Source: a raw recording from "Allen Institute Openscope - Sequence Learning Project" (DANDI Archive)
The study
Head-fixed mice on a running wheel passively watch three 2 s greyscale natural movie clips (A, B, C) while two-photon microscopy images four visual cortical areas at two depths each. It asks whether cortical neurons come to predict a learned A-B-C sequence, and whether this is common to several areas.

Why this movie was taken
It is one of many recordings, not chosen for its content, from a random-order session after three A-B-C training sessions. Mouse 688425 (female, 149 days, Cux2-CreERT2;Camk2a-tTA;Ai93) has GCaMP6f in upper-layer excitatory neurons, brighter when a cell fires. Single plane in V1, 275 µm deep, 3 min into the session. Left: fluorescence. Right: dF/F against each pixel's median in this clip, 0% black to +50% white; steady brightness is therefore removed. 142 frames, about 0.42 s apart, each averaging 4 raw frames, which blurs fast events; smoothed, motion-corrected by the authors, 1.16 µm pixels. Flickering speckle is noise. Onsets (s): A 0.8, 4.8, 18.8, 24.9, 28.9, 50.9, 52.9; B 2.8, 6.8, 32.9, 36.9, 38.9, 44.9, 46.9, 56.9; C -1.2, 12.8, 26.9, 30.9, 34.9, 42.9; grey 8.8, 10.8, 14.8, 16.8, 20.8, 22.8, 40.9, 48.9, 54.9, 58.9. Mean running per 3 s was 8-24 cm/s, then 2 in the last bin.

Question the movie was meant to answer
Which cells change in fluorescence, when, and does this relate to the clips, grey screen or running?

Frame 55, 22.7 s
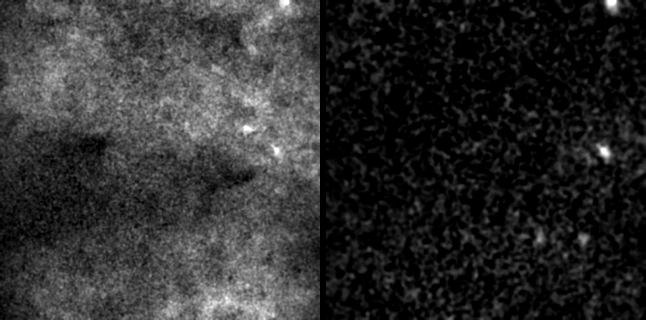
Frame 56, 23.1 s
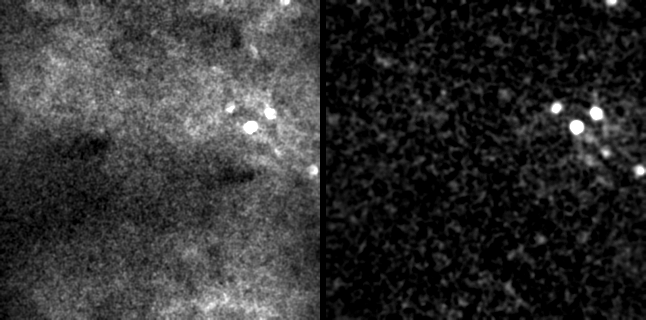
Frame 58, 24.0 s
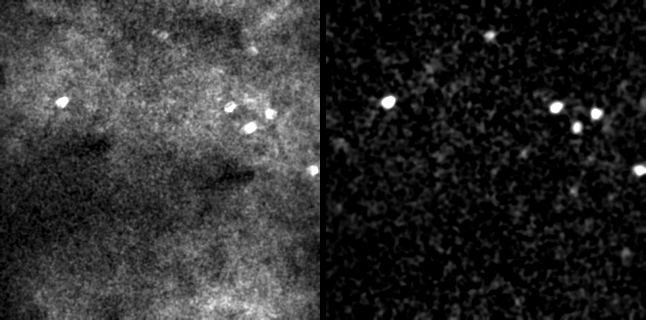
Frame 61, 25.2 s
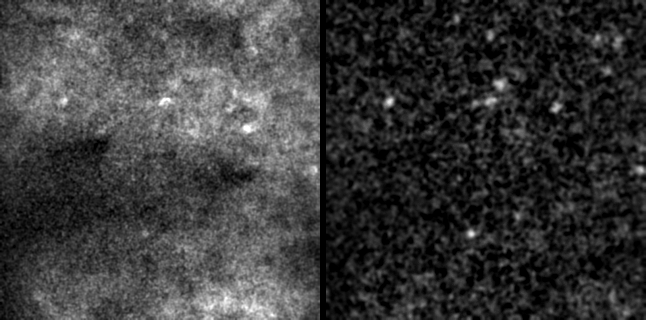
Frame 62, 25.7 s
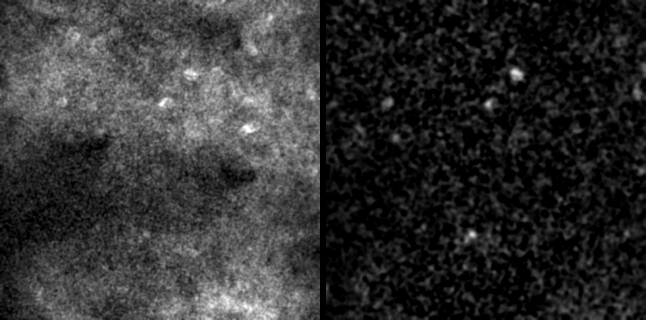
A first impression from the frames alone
Largest joint burst occurs in grey and skips a capable neighbour lying among the members. Seen: between 22.7 and 23.1 s three cells reach or approach the ceiling together with a right-border site, on an unchanging screen; they later fall out of step. The persistently bright neighbour just above the brightest member, active at 15.6-18.9 s, shows no clear rise, so recruitment is cell-specific and not a local haze. I do not see the same triplet together again in the sheets. Known: similarly tuned upper-layer neurons connect preferentially. Inference: spontaneous ignition of a recurrent ensemble, or internal replay.

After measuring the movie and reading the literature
Four V1 cells flash together once on grey
While a running mouse faced a blank grey screen, four nerve cells in one part of the imaged visual cortex lit up within the same half second while a bright cell among them stayed silent, but this happened once, most neighbouring cells were silent too, and the cause was not measured.

Upper-layer excitatory cells in mouse V1 fire sparsely, and small groups sometimes fire together without a stimulus. The reader picked one such moment and proposed an ensemble igniting by itself or replay. The tests that would decide this, pupil and face video, the whole session and raw-rate timing, could not be run.

What is seen is one event. Between 22.7 and 23.1 s, on a grey screen unchanged since 20.8 s, four of four named cells rise in the same 0.42 s frame: three to 52-69% dF/F and one, display-saturated, to at least 26%. They fade over about 2 s. The image moves by at most 0.25 px and the whole field brightens by 2-3%, as it often does. It is the largest summed activity of this minute. Averaging and the display ceiling can make cells look more simultaneous and more equal than they are, but cannot create these rises.

The skipped neighbour is real but says less than it seems. It stays at 1.1 +/- 1.7%, which argues against haze; yet 5 of 8 detected sites within 50 um, and 20 of 25 within 90 um, were silent too. The group is also not closed: one site peaks a frame earlier, another rises a frame later and a cell about 220 um away two frames later.

How unusual is it? The number of cells starting together matches time-shuffled data (p 0.32 for all onsets, 0.40 for large ones). Amplitude sums and some local windows stand out (p 0.003-0.05), without correction for the several windows tried. Without the event the four cells are essentially uncorrelated, though two of them have no other events, so this is weak evidence.

One other movie is the same field in the same mouse three days earlier. One member is silent there, so the full group could not recur; the rest share only isolated frames (36 and 92, depending on the test). It had no grey screen. Two minutes cannot show or disprove an ensemble. Joint peaks in two other movies came during clip B, so they are not particular to grey.

The cause is untested. Shared input, recurrent excitation and an eye movement all fit; saccade responses are known in this mouse line and tend to be stronger on grey. Running was at a local low. Replay has no positive support.

The nearest paper opened, PMC8376248, already describes stable and transient coactive groups during a blank screen in L2/3. The record does not mention this event. Nothing is left as new beyond one well-seen example.

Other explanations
1) Saccade or other movement on grey as trigger: about 30%, part of the 70% above. For: saccade-responsive neurons occur in Cux2;Ai93 mice, and responses tend to be larger on grey than in natural movies (PMC10506534). Against: nothing measured here; running averaged 9 cm/s in 21-24 s, below its neighbours (16, 12), so no running surge at 3 s resolution. 2) Chance overlap of independent cells: about 20%. For: onset count p 0.32, large-onset count p 0.40, single-frame 50 um cluster p 0.12 (time shuffle) and 0.16 (position shuffle). Against: amplitude sums p 0.003-0.03; all onsets within 50 um in 2 frames p 0.04 and 0.09; large onsets within 90 um in 2 frames p 0.006 and 0.032. Eight window choices were tried on this movie, uncorrected. 3) A habitual ensemble: not supported, not excluded. Correlations among A-D fall from 0.48-0.87 to -0.12-0.23 without the event, but A and B have no other events, so only C-D could show anything. 4) Replay or expectation of A-B-C: under 5%. The event is 2.3 s after a clip A ended, when C would follow; D also fires about 2 s after the only other A-then-grey change, but the population match there ranks only about 9th of 118 alignments. 5) Motion, focus or haze: under 3%. 6) Epileptiform event of Ai93 lines: under 3%; those are large-area, brief and repeat at 0.1-0.5 Hz, and Cux2;Ai93 was affected in 1 of 7 mice (PMC5604087). Processing: averaging 4 raw frames widens 'together' to 0.42 s and could hide a sequence; the +50% ceiling makes unequal cells look equal; the one-minute excerpt makes 'largest' and 'once' local statements. None could create rises of 50-69% in separate cells.

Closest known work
Nearest: PMC8376248 (opened in passages). Same - L2/3 pyramidal ensembles in awake mouse visual cortex during a static blank screen and stimuli, found by shift-shuffled coactivity, some of them transient to one session; differs - many repeats and whole sessions, against one event here. Nothing is left as new beyond a single example. PMC10506534 (opened in passages): Cux2;Ai93 cells respond to saccades on a grey screen; differs - eye tracked, single-cell statistics. PMC13012721 (opened in passages): noise correlations in mouse visual cortex depend on factors including distance and tuning similarity; differs - population statistics across areas. PMC5604087 (opened in passages): epileptiform events in Ai93 lines; differs in extent, rate, duration. Abstracts only: PMC9534749, PMC10054929, PMC5519560.

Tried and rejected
Motion or focus shift and local haze: rejected. Unusual onset count: not above shuffle. Same-frame 50 um clustering: p 0.12-0.16. N as a meaningful exception: rejected, since 5 of 8 nearby sites were silent. More activity on grey: without the event, mean summed activity is 16.1 on grey and 20.1 in clips. Repeat after the other A-then-grey change: not distinctive. Recurrence 3 days earlier: triplet never, isolated pair overlaps in frames 36 and 92 only. Naive coincidence probability for A-D (2e-6): discarded because the cells were picked after seeing the event. My first draft said two cells 'never' fire together earlier and gave N's silence more weight; a check narrowed both.

